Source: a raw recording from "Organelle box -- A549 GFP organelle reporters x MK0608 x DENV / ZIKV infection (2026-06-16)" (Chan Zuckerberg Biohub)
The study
Live A549 human lung adenocarcinoma cells carrying one GFP organelle marker and one mCherry virus reporter are filmed with MK-0608, an inhibitor of viral genome replication, or DMSO vehicle, with or without dengue or Zika virus.

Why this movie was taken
It is one of 7 fields of the uninfected, 30 µM MK-0608 condition, a drug control for the uninfected DMSO and Zika-infected wells. Top left: GFP-SEC61B (endoplasmic reticulum), maximum projection. Top right: label-free phase, one plane. Bottom left: mCherry pAL17, a Zika translocation sensor; from general knowledge, such sensors sit in the endoplasmic reticulum and enter the nucleus when cut by viral protease. Bottom right: merge, GFP green, mCherry magenta. Spinning-disk confocal, 0.353 µm per pixel, four frames at 0, 6, 12 and 18 h after the first. Cells can move, divide or detach unseen between frames, and the projection may not span their whole depth. Gamma 0.7, fixed contrast; the brightest parts can saturate. No bleaching, drift or focus correction. Fields of one well may overlap and are not independent replicates. The field was not chosen for its content.

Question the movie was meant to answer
Without virus but with the drug, how do the cells, the endoplasmic reticulum marker and the sensor look over 18 h, and does anything change?

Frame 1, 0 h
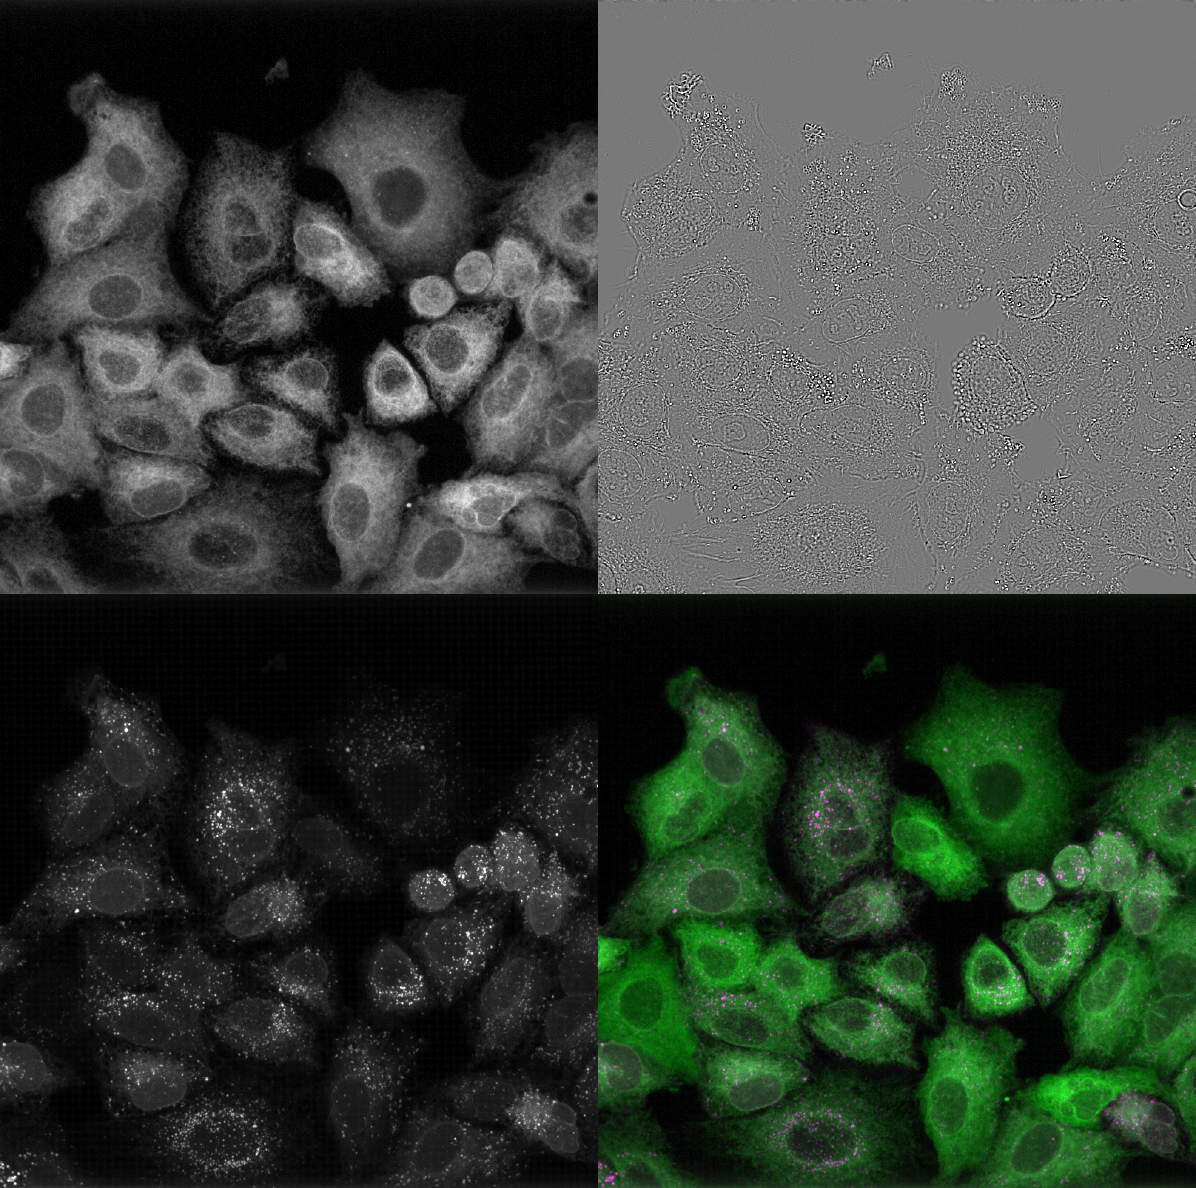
These A549 cells, an epithelial line from a lung adenocarcinoma, form a loose sheet with a free edge and internal gaps. SEC61B belongs to the ER's protein-translocation channel, so its GFP fusion traces the membrane network that flaviviruses remodel into replication sites. The sensor probably sits in the same membrane until NS2B-NS3 protease cuts it and releases mCherry to the nucleus. MK-0608, an adenosine analogue, is known to block viral RNA synthesis; with no virus here, this well tests whether drug and reporters alone disturb the cells.

At the outset most cells are spread and attached. Their ER is continuous with the nuclear envelope, densest around the nucleus and lacy toward thin margins. The sensor gives a faint ER-like haze and nuclear rim, plus many cytoplasmic puncta, often perinuclear. These may be lysosomes holding acid-resistant mCherry, or aggregates; no marker distinguishes them. No nucleus stands out with strong mCherry, as expected without protease, though faint nuclear signal may include ER above and below. Expression of the two reporters varies independently between cells. A few small rounded cells could be dividing, newly divided or poorly attached, and several nuclei look lobed or paired. One frame cannot attribute any of this to the drug.

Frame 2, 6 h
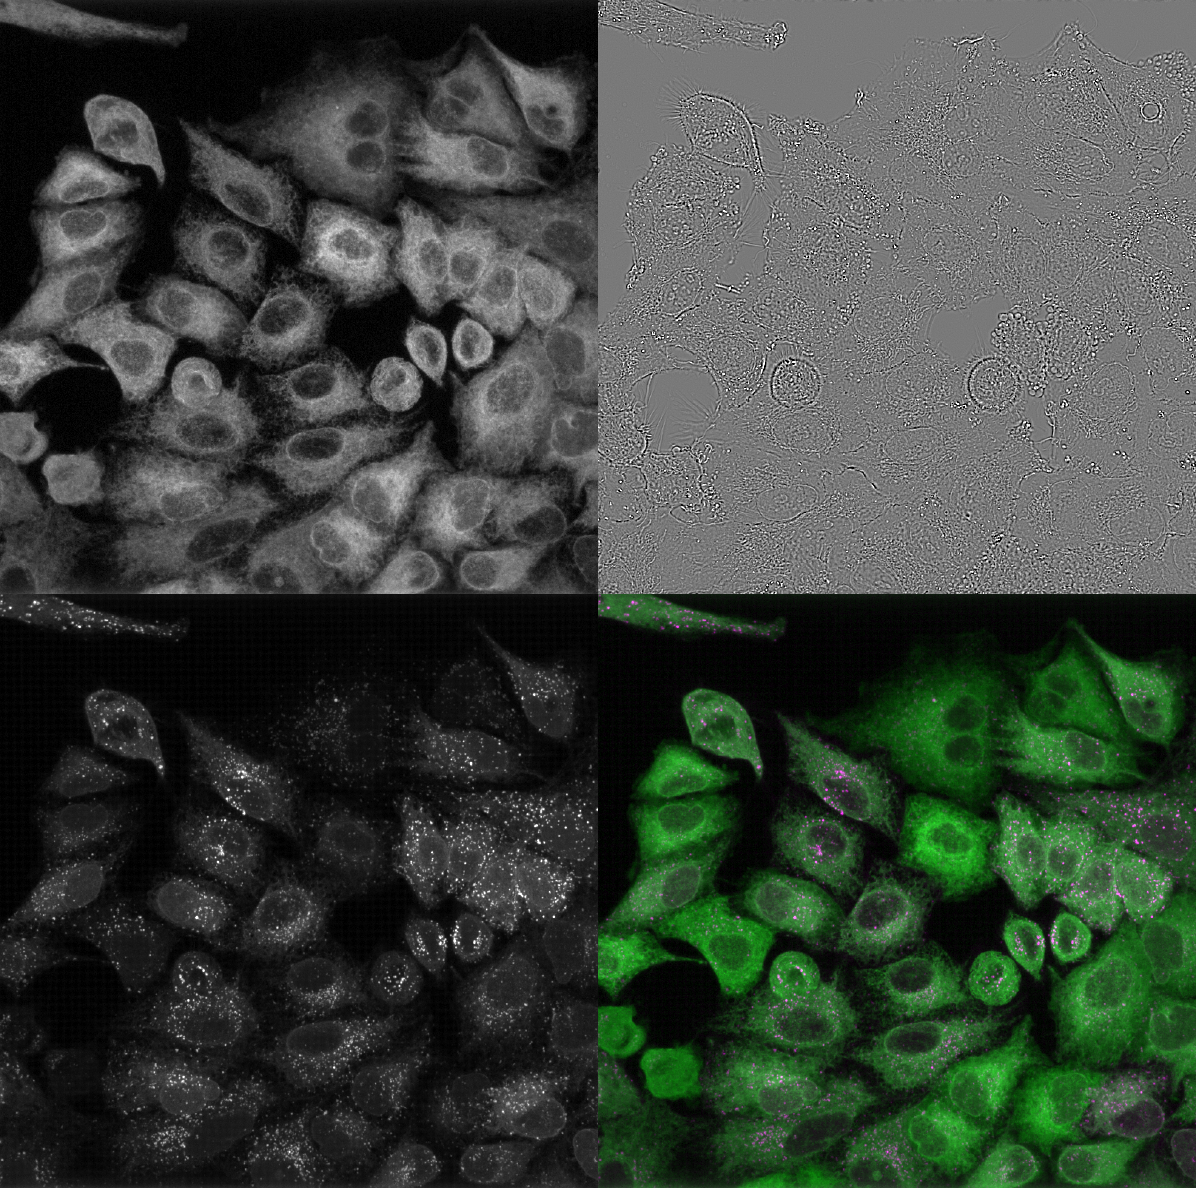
The cells keep moving and dividing in MK-0608, with no visible collapse of the ER. Nuclei in view have risen from about 33 to about 45, partly by immigration, and an elongated cell has entered beyond the free edge. Two cells have become spheres about 19 µm across, with ER around a dim interior and no nuclear rim, so they are probably mitotic. The tapered cell with retraction fibres is probably entering mitosis too: its ER shows no smooth rim around an irregular dark centre that also excludes the sensor. Beside one sphere, two small blebbing cells with nuclear rims and matching bands of sensor puncta flanking their nuclei have probably just divided, although two contracted neighbours could look similar. Two compact, sensor-poor cells beside a fresh gap may be daughters of the flat cell that lay there.

The sensor-rich, SEC61B-poor cell with paired nuclei has probably separated into two. The round, puncta-rich cells may have spread into the adjacent cluster. The large SEC61B-positive cell, if it is the same one, now holds two smaller nuclei, suggesting failed or unfinished cytokinesis. A second, equally sensor-poor binucleate cell now lies next to it, so an immigrant or an abnormal division is also possible.

The sensor remains punctate with faint nuclear rims, and no nucleus fills strongly, so there is still no sign of cleavage.

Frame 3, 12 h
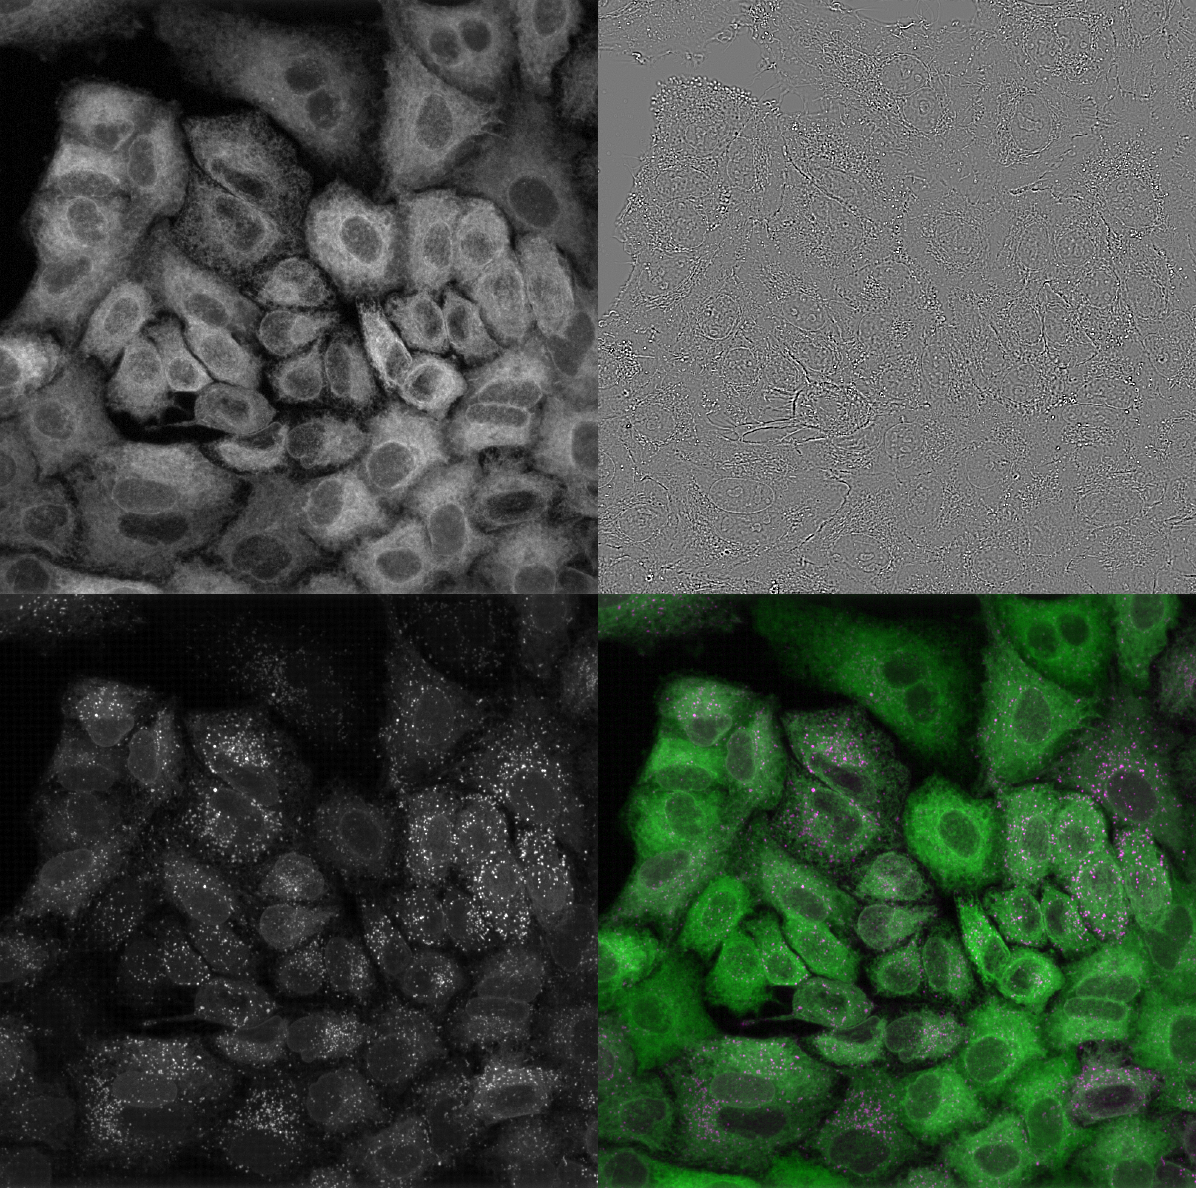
The cells keep proliferating in MK-0608 and the sheet closes most of its gaps, from about 74% to 90% of the field, by spreading, migration and probably division. Neither spherical cell remains, and small, closely apposed cells with matched ER and sensor levels now fill that region. These are probably daughters, which supports the mitotic reading, although I cannot assign each pair to a parent. The blebbing, sensor-rich pair beside the former gap has probably smoothed and flattened into neighbours still touching. Where a large SEC61B-positive cell lay, two flat nuclei now face each other, as expected after a recent division. The tapered edge cell has probably divided, as two sensor-rich cells with restored nuclear rims lie there. At the last internal gap another cell trails retraction fibres; its irregular nuclear area has no clear rim and little sensor, so it may be rounding for mitosis.

The large binucleate cell still has both nuclei in one cytoplasm, which favours failed cytokinesis over delayed separation. Its sensor-poor binucleate neighbour has not separated either.

The ER remains reticular with clear nuclear rims in interphase cells. The sensor stays punctate, with only faint signal over nuclei, so cleavage is still not apparent.

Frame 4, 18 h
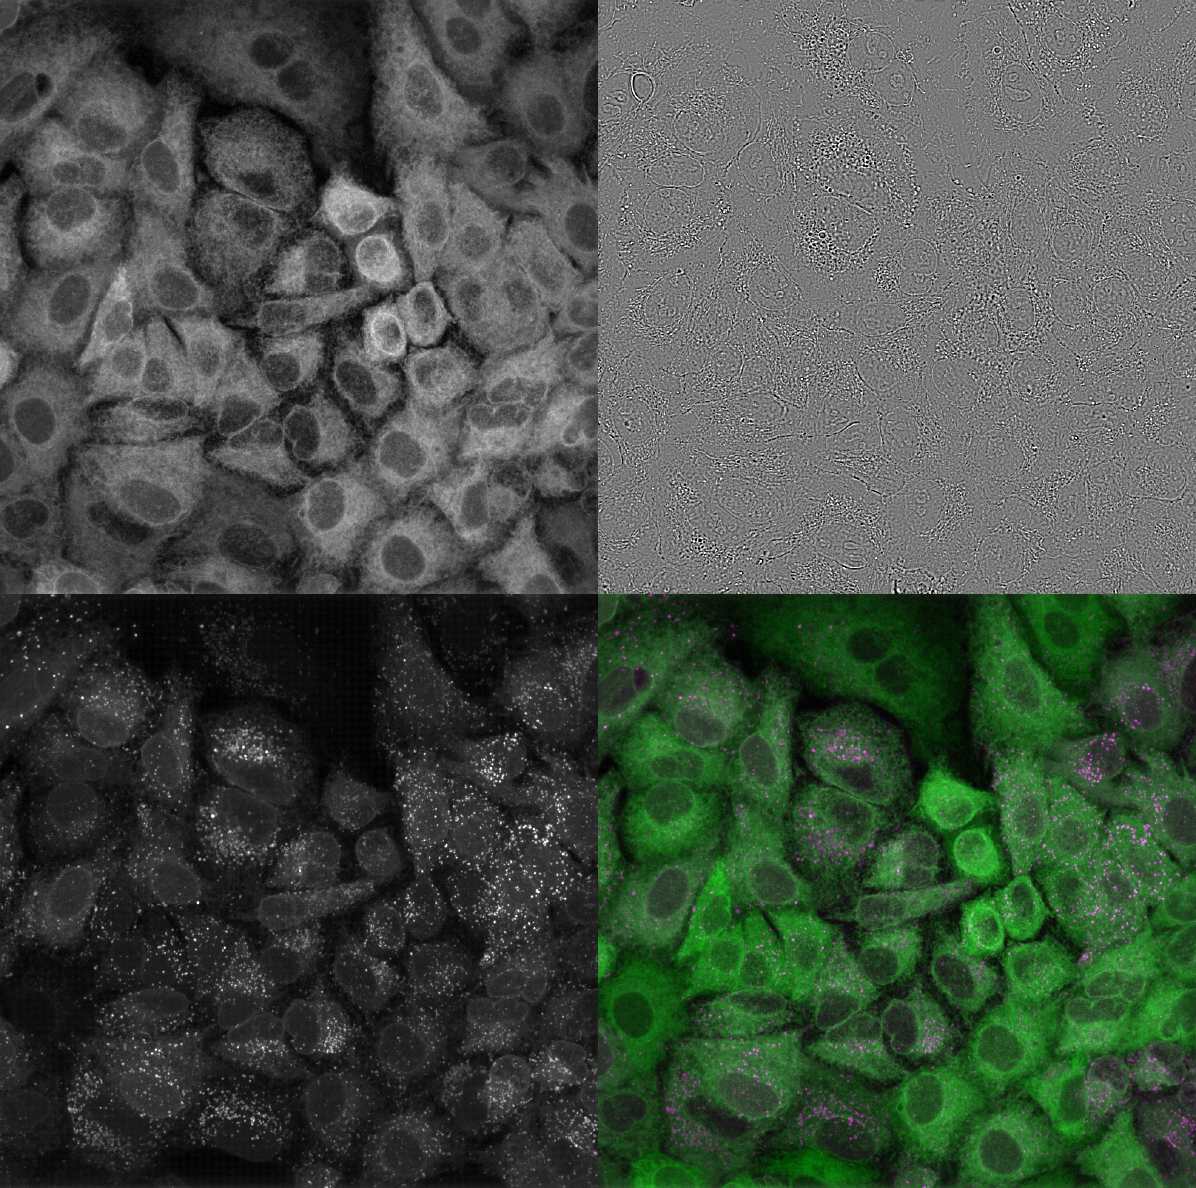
The cells continue to divide and spread in MK-0608, so they now cover about 97% of the field. Near the last thinly covered strip, two compact SEC61B-rich cells probably descend from the single bright cell there before. Elsewhere two small sensor-rich, SEC61B-poor cells have replaced one such cell, probably a second division; both mitoses fell between frames. Cells now occupy the former free edge, and the cell that trailed retraction fibres, or a neighbour or daughter, has flattened across the internal gap with a clear nuclear rim. The puncta-rich cluster has broadened and its ER is dimmer, while average ER signal over the whole sheet is unchanged, so spreading explains this better than bleaching.

The large binucleate cell still has not separated, further supporting failed cytokinesis. The two sensor-positive cells with lacy ER look rounder and more granular than at 12 h. The granules crowd where the sensor puncta do, so lysosomes are plausible, with lipid droplets or vacuoles as alternatives. Their apparent binucleate predecessor was already granular at 0 h, which argues against a new drug effect.

The ER elsewhere stays reticular with intact rims. The sensor remains punctate and no nucleus fills strongly, so 18 h of drug and reporters produced no obvious false cleavage signal or widespread toxicity. Its signal per covered area has risen by about a quarter since 0 h, from accumulation or thicker, denser cells.

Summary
In these A549 cells, SEC61B marks the ER, where flaviviruses build their replication sites. The sensor presumably sits in the same membrane and would release mCherry to the nucleus if viral protease cut it. MK-0608 blocks viral RNA synthesis, but here there is no virus to inhibit.

At 0 h the cells form a loose sheet with gaps, a reticular ER and punctate sensor. By 6 h they have moved and crowded together; two spherical cells, with ER gathered around the interior, are probably in mitosis, a tapered cell is probably entering it, and a small blebbing pair has probably just divided. By 12 h the spheres are gone, and small, closely apposed cells with matched reporter levels, probably daughters, fill many of the gaps. By 18 h cells cover about 97% of the field, up from about 67%, and nuclei in view have risen from about 33 to about 60, through probable division plus immigration. A compact SEC61B-rich pair and a sensor-rich pair have each probably replaced one cell. Interphase nuclei stay outlined by ER, and the sensor remains punctate, with no nucleus strongly filled.

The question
Largely answered for gross effects. Across all four frames nearly all cells stay attached and the ER stays reticular with clear nuclear rims, apart from the probable mitotic cells. The sensor stays in puncta with faint rims and haze, so there is no obvious spontaneous cleavage or widespread toxicity. A Zika-infected DMSO field shows many nuclei filled with mCherry by 18 h, so the sensor can respond and its silence here is informative. What changes is the population: probable mitoses, daughter-like pairs and a denser sheet. ER signal per covered area is constant, so bleaching is not apparent. Sensor signal per covered area rises by about a quarter, and it rises similarly in two uninfected DMSO fields, so this is not specific to the drug; accumulation, thicker cells and scattered light could all contribute.

Those two DMSO fields also close their gaps by 18 h, so no large growth defect is evident. Slower growth or a subtle ER change cannot be excluded from so few fields with different starting densities.

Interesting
1. A large SEC61B-rich, sensor-poor cell seems to go from one nucleus (0 h) to two smaller ones (6 h), still together at 18 h. This could be failed cytokinesis. A second sensor-poor binucleate cell beside it at 6 and 12 h leaves fusion, immigration or an abnormal division of one large cell as alternatives. I am fairly sure the large cell stays binucleate, less sure of its origin. Minute-scale filming with a DNA and membrane marker, with and without drug, would test it.

2. Puncta load differs between cells but matches within neighbouring groups, most clearly in the puncta-rich cluster from 6 h onward. Daughters may inherit expression level or undegraded lysosomal mCherry, which is known to stay fluorescent in lysosomes [PMC3931630]. The pattern is clear; the lineage and compartment are guesses. Lineage tracking, a LAMP1 marker and lysosomal inhibitors would test them.

3. Two sensor-rich, SEC61B-poor cells, probably sisters, have many phase-visible granules at 18 h, crowded with the sensor puncta beside each nucleus. Their apparent binucleate predecessor was already granular at 0 h, and strongly granular cells also occur in DMSO, so this looks more like a cell-to-cell difference than a drug response. Lysosome or lipid accumulation is a guess, and focus affects the contrast. Lysosomal and lipid dyes with phase z-stacks, in drug, DMSO and reporter-free cells, would separate the causes.

